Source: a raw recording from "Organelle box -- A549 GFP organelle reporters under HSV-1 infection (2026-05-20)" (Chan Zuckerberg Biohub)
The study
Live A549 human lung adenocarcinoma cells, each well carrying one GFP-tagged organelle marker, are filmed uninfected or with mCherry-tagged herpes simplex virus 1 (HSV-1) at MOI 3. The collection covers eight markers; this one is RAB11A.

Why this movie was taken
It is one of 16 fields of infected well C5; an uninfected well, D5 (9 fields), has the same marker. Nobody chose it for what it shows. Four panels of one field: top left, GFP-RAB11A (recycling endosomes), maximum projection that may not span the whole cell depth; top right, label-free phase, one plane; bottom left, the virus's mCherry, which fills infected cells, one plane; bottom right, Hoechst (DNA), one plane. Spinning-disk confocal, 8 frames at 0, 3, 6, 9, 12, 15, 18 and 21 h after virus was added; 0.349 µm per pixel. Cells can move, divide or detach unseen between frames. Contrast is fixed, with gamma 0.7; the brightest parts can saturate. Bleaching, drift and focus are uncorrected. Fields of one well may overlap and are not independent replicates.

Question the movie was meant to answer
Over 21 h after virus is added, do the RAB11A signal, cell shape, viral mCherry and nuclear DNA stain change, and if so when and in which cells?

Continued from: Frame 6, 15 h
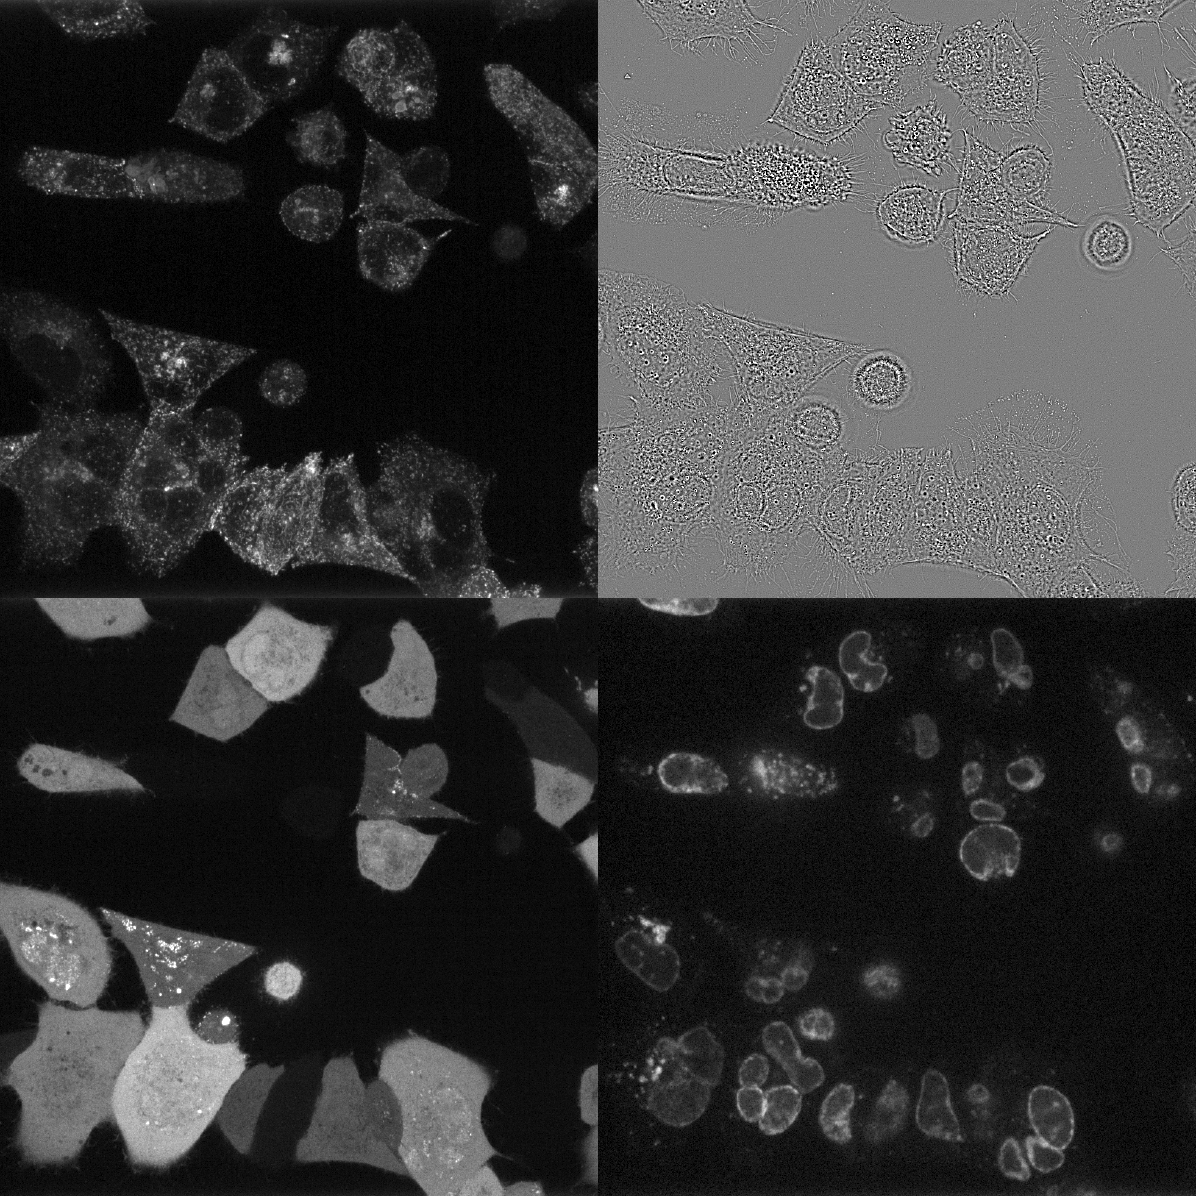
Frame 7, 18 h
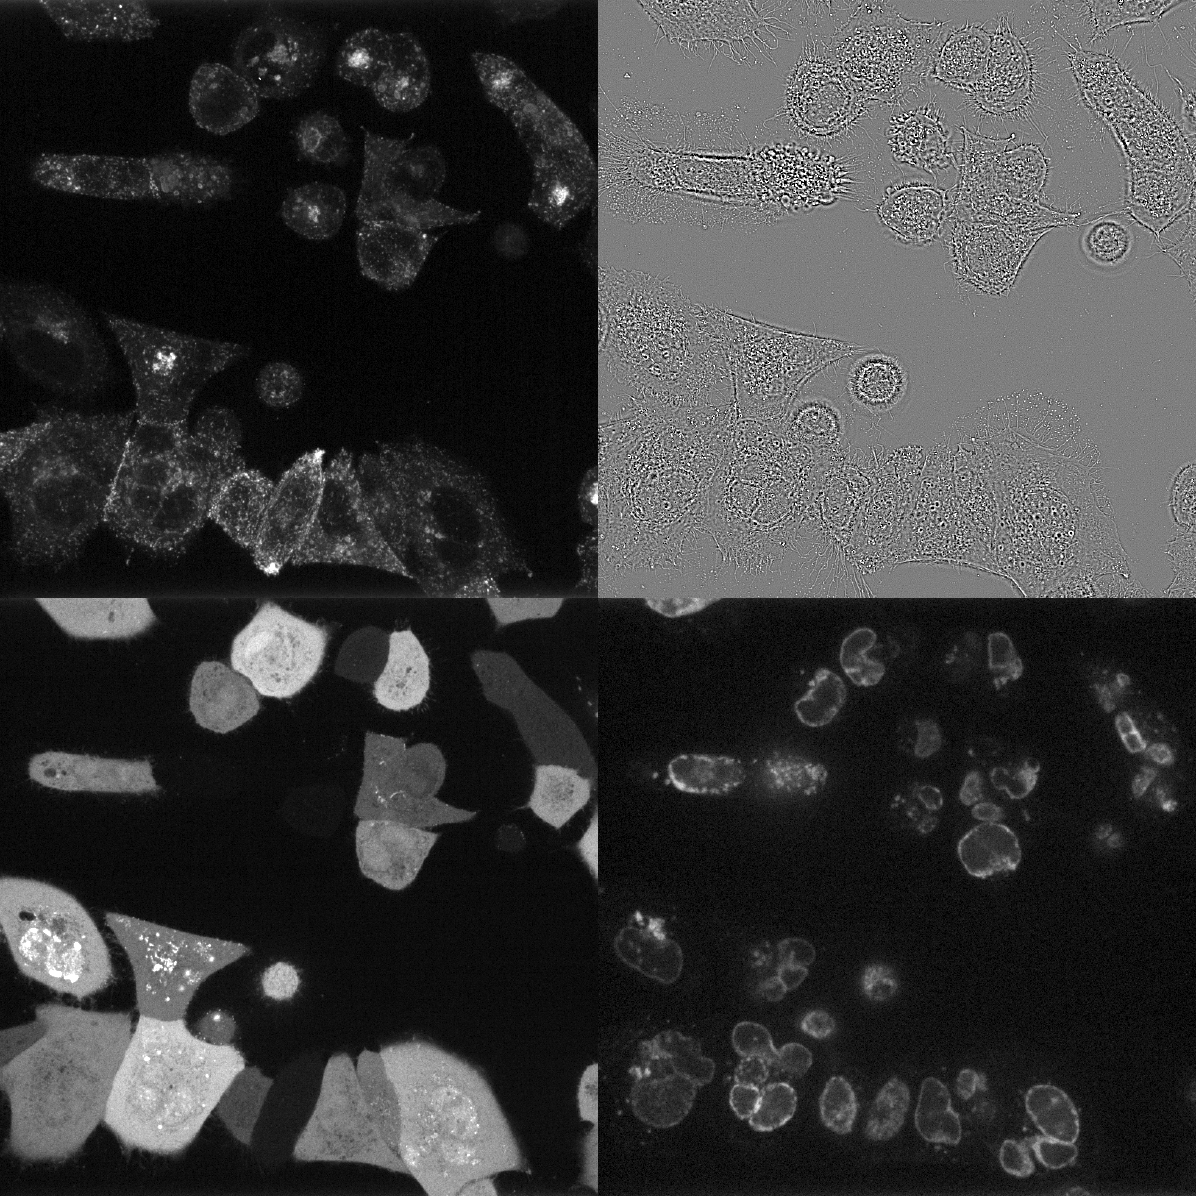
Late infection is maturing unevenly. The crescent-shaped cell brightens sharply and its partner, barely detectable at 15 h, becomes weakly mCherry-positive, while the polygonal and small rounded cells stay near a plateau. The dye-spotted and granular cells remain essentially negative. One upper-pair cell loses its points and rounds, whereas the triangular cell stays spread.

mCherry bodies enlarge in the broad cell and multiply in the rightmost lower-island cell, in both mostly within the Hoechst-defined nuclei, whose DNA is confined to rims. They may be nuclear viral assemblies, though bodies just above or below the nucleus are possible.

In the triangular cell the bodies extend through the cytoplasm, and its RAB11A has condensed into a compact focus, about two-fifths of which overlaps them. Viral cargo may meet recycling membranes there, but overlap does not prove association. RAB11A also forms strong foci in the crescent cell, its weak partner and a nearly mCherry-negative rounded cell, so clustering does not require strong expression. Uninfected cells form no such coarse clumps on an emptied cytoplasm, which makes an infection-related cause more likely. Strongly positive lower-island cells keep only dim puncta and some border signal, while the polygonal cell's chromatin rim changes little.

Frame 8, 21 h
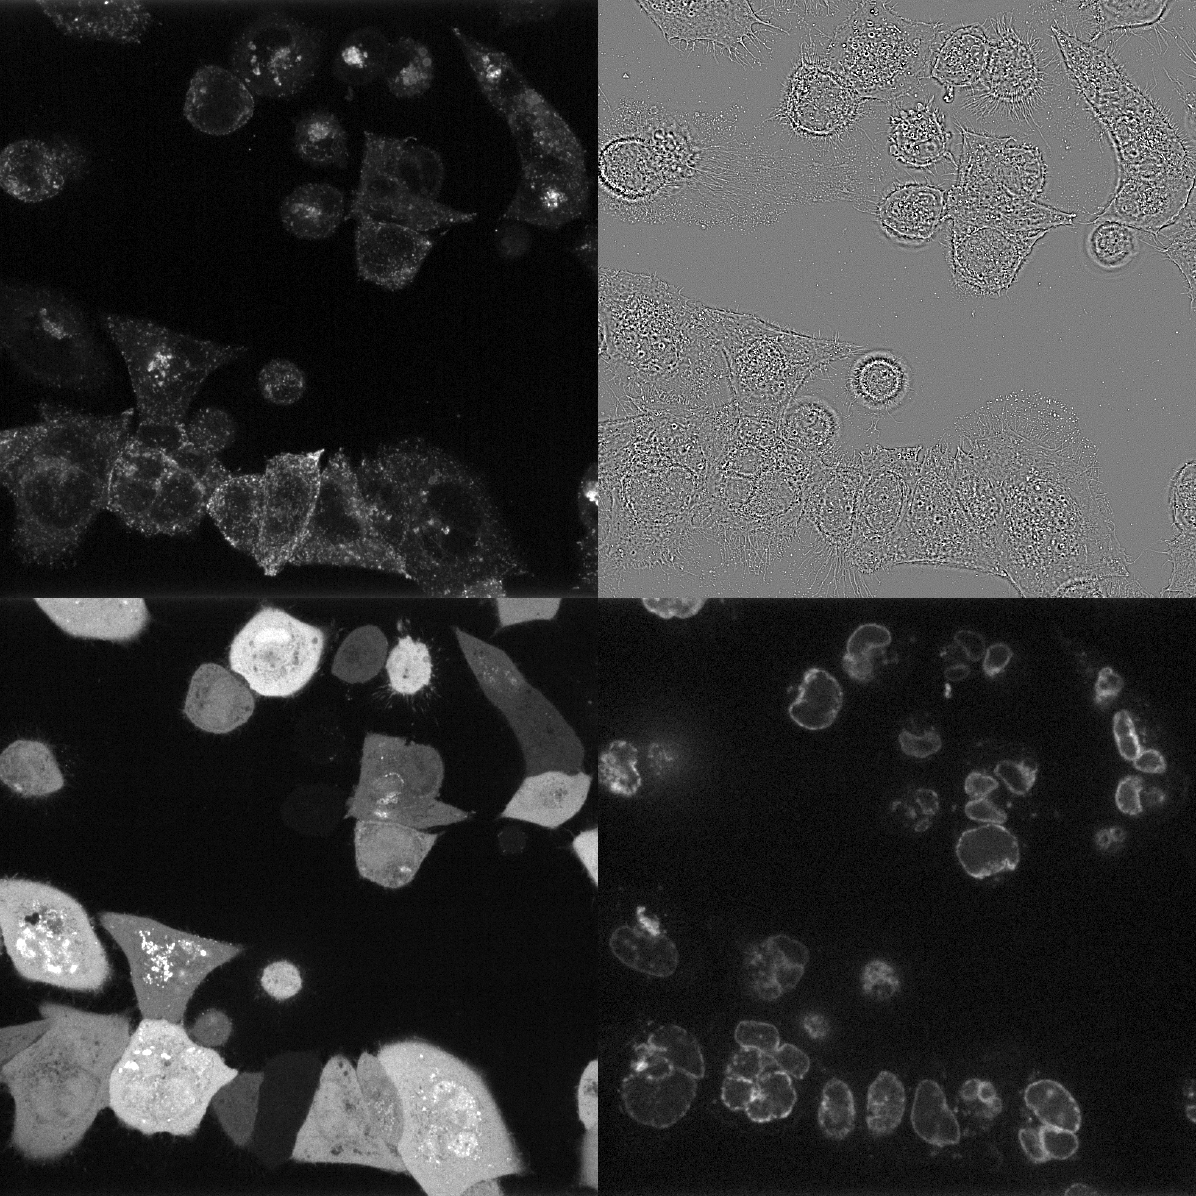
Late infection now combines continued viral protein build-up with loss of adhesion in some cells, but no clear lysis. The elongated mCherry-positive cell retracts into a round body, and the still-negative dye-spotted cell comes with it, leaving a field of retraction fibres; their contact may have pulled it along. The crescent-shaped cell also rounds, while its partner, still weak, roughly doubles its mCherry.

mCherry bodies enlarge in the strongest lower-island cell and gather more tightly in the triangular cell. There the RAB11A focus dims by about a third and breaks into a chain of spots, but still lies among the mCherry bodies with nearly as much overlap as at 18 h. The two compartments have stayed neighbours for three hours, which fits viral cargo meeting recycling membranes without proving it. RAB11A remains compact in the crescent cell, its partner and the granular negative cell, so clustering does not scale with viral expression.

The polygonal cell's chromatin rim is stable. A lower-island cell with very little mCherry, between brighter neighbours, keeps mottled DNA through its nucleus with only a thin edge like that of uninfected nuclei, and it keeps its RAB11A bright. Its mCherry has crept up since 12 h but is still more than tenfold below the strongest cells, so chromatin displacement and RAB11A loss there lag with viral expression, as expected if infection causes both.

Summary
HSV-1 must deliver its genome to the nucleus and express its genes before mCherry fills a cell, while RAB11A membranes recycle cargo to the cell surface. At 0 h the spread islands are mCherry-negative with scattered RAB11A puncta and some juxtanuclear foci. By 3–6 h many cells, including mCherry-negative ones, have contracted and left retraction fibres; some later respread. mCherry is barely detectable at 3 h, fills a minority of cells by 6 h and most by 12 h, then keeps rising in late starters while some early starters plateau. From 6 h, and widely by 12 h, DNA stain moves to nuclear rims around dim interiors, consistent with viral replication compartments displacing chromatin (PMC5378911). Coarse mCherry bodies grow from 12 to 21 h. RAB11A becomes compact in several cells from 15 h while its overall signal in cells falls by about half over the movie. By 21 h some cells have rounded, without clear lysis. Uninfected fields instead spread, divide and close their gaps.

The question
All four readouts change, and none changes this way in three uninfected fields. The rise of mCherry is clear and asynchronous; the dye-spotted and granular cells stay essentially negative. Shape changes first: islands lose about a fifth of their area by 6 h and 30% by 9 h, whereas uninfected islands expand, so contraction belongs to the infected well, although mCherry-negative cells share it. DNA rims start in some positive cells at 6 h; by 21 h about 45% of measured nuclei have strong rims, against 0–12% in uninfected fields. RAB11A signal falls mainly in strongly expressing cells (a third to a half from 9 to 21 h in most) and is steady in uninfected fields, so bleaching alone is not the cause; reduced synthesis of the reporter under viral host shutoff is possible. Its clustering is specific to infected fields but does not scale with mCherry. A second infected field agrees, but only one well of each kind was compared; more wells and 3D stacks are needed.

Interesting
1. mCherry bodies occupy the cytoplasm of the triangular cell but lie mostly within nuclear outlines in the broad and rightmost lower-island cells (15–21 h). The nuclear ones are probably viral assemblies; the cytoplasmic ones could be assemblies or lysosomal mCherry. The bodies are certain; their identity and exact depth are not. Confocal stacks with capsid, lamin and LAMP1 labels would tell.

2. The broad cell, whose RAB11A began diffuse, has a juxtanuclear cluster at 18–21 h, and compact foci form in strongly, weakly and nearly negative cells. Uninfected cells have softer juxtanuclear foci but not these coarse clumps. RAB11A membranes may gather at a centrosome or a viral envelopment site, since HSV-1 envelopment uses recycling membranes and Rab11 (PMC8262985), or as a stress response in the infected culture. An infection-related cause is likely; the mechanism is not known. Centrosome and glycoprotein labels and a replication inhibitor would test this.

3. One lower-island cell has more than tenfold less mCherry than the strongest cells, rising slowly from 12 h. It keeps mottled DNA without a clear rim, and bright RAB11A. It acts as an internal comparison: DNA and RAB11A change little where viral expression is low. Its infection may be late or restricted; confidence is moderate, since it is one cell. Staining for ICP4 and ICP8 and viral-genome FISH would distinguish these.

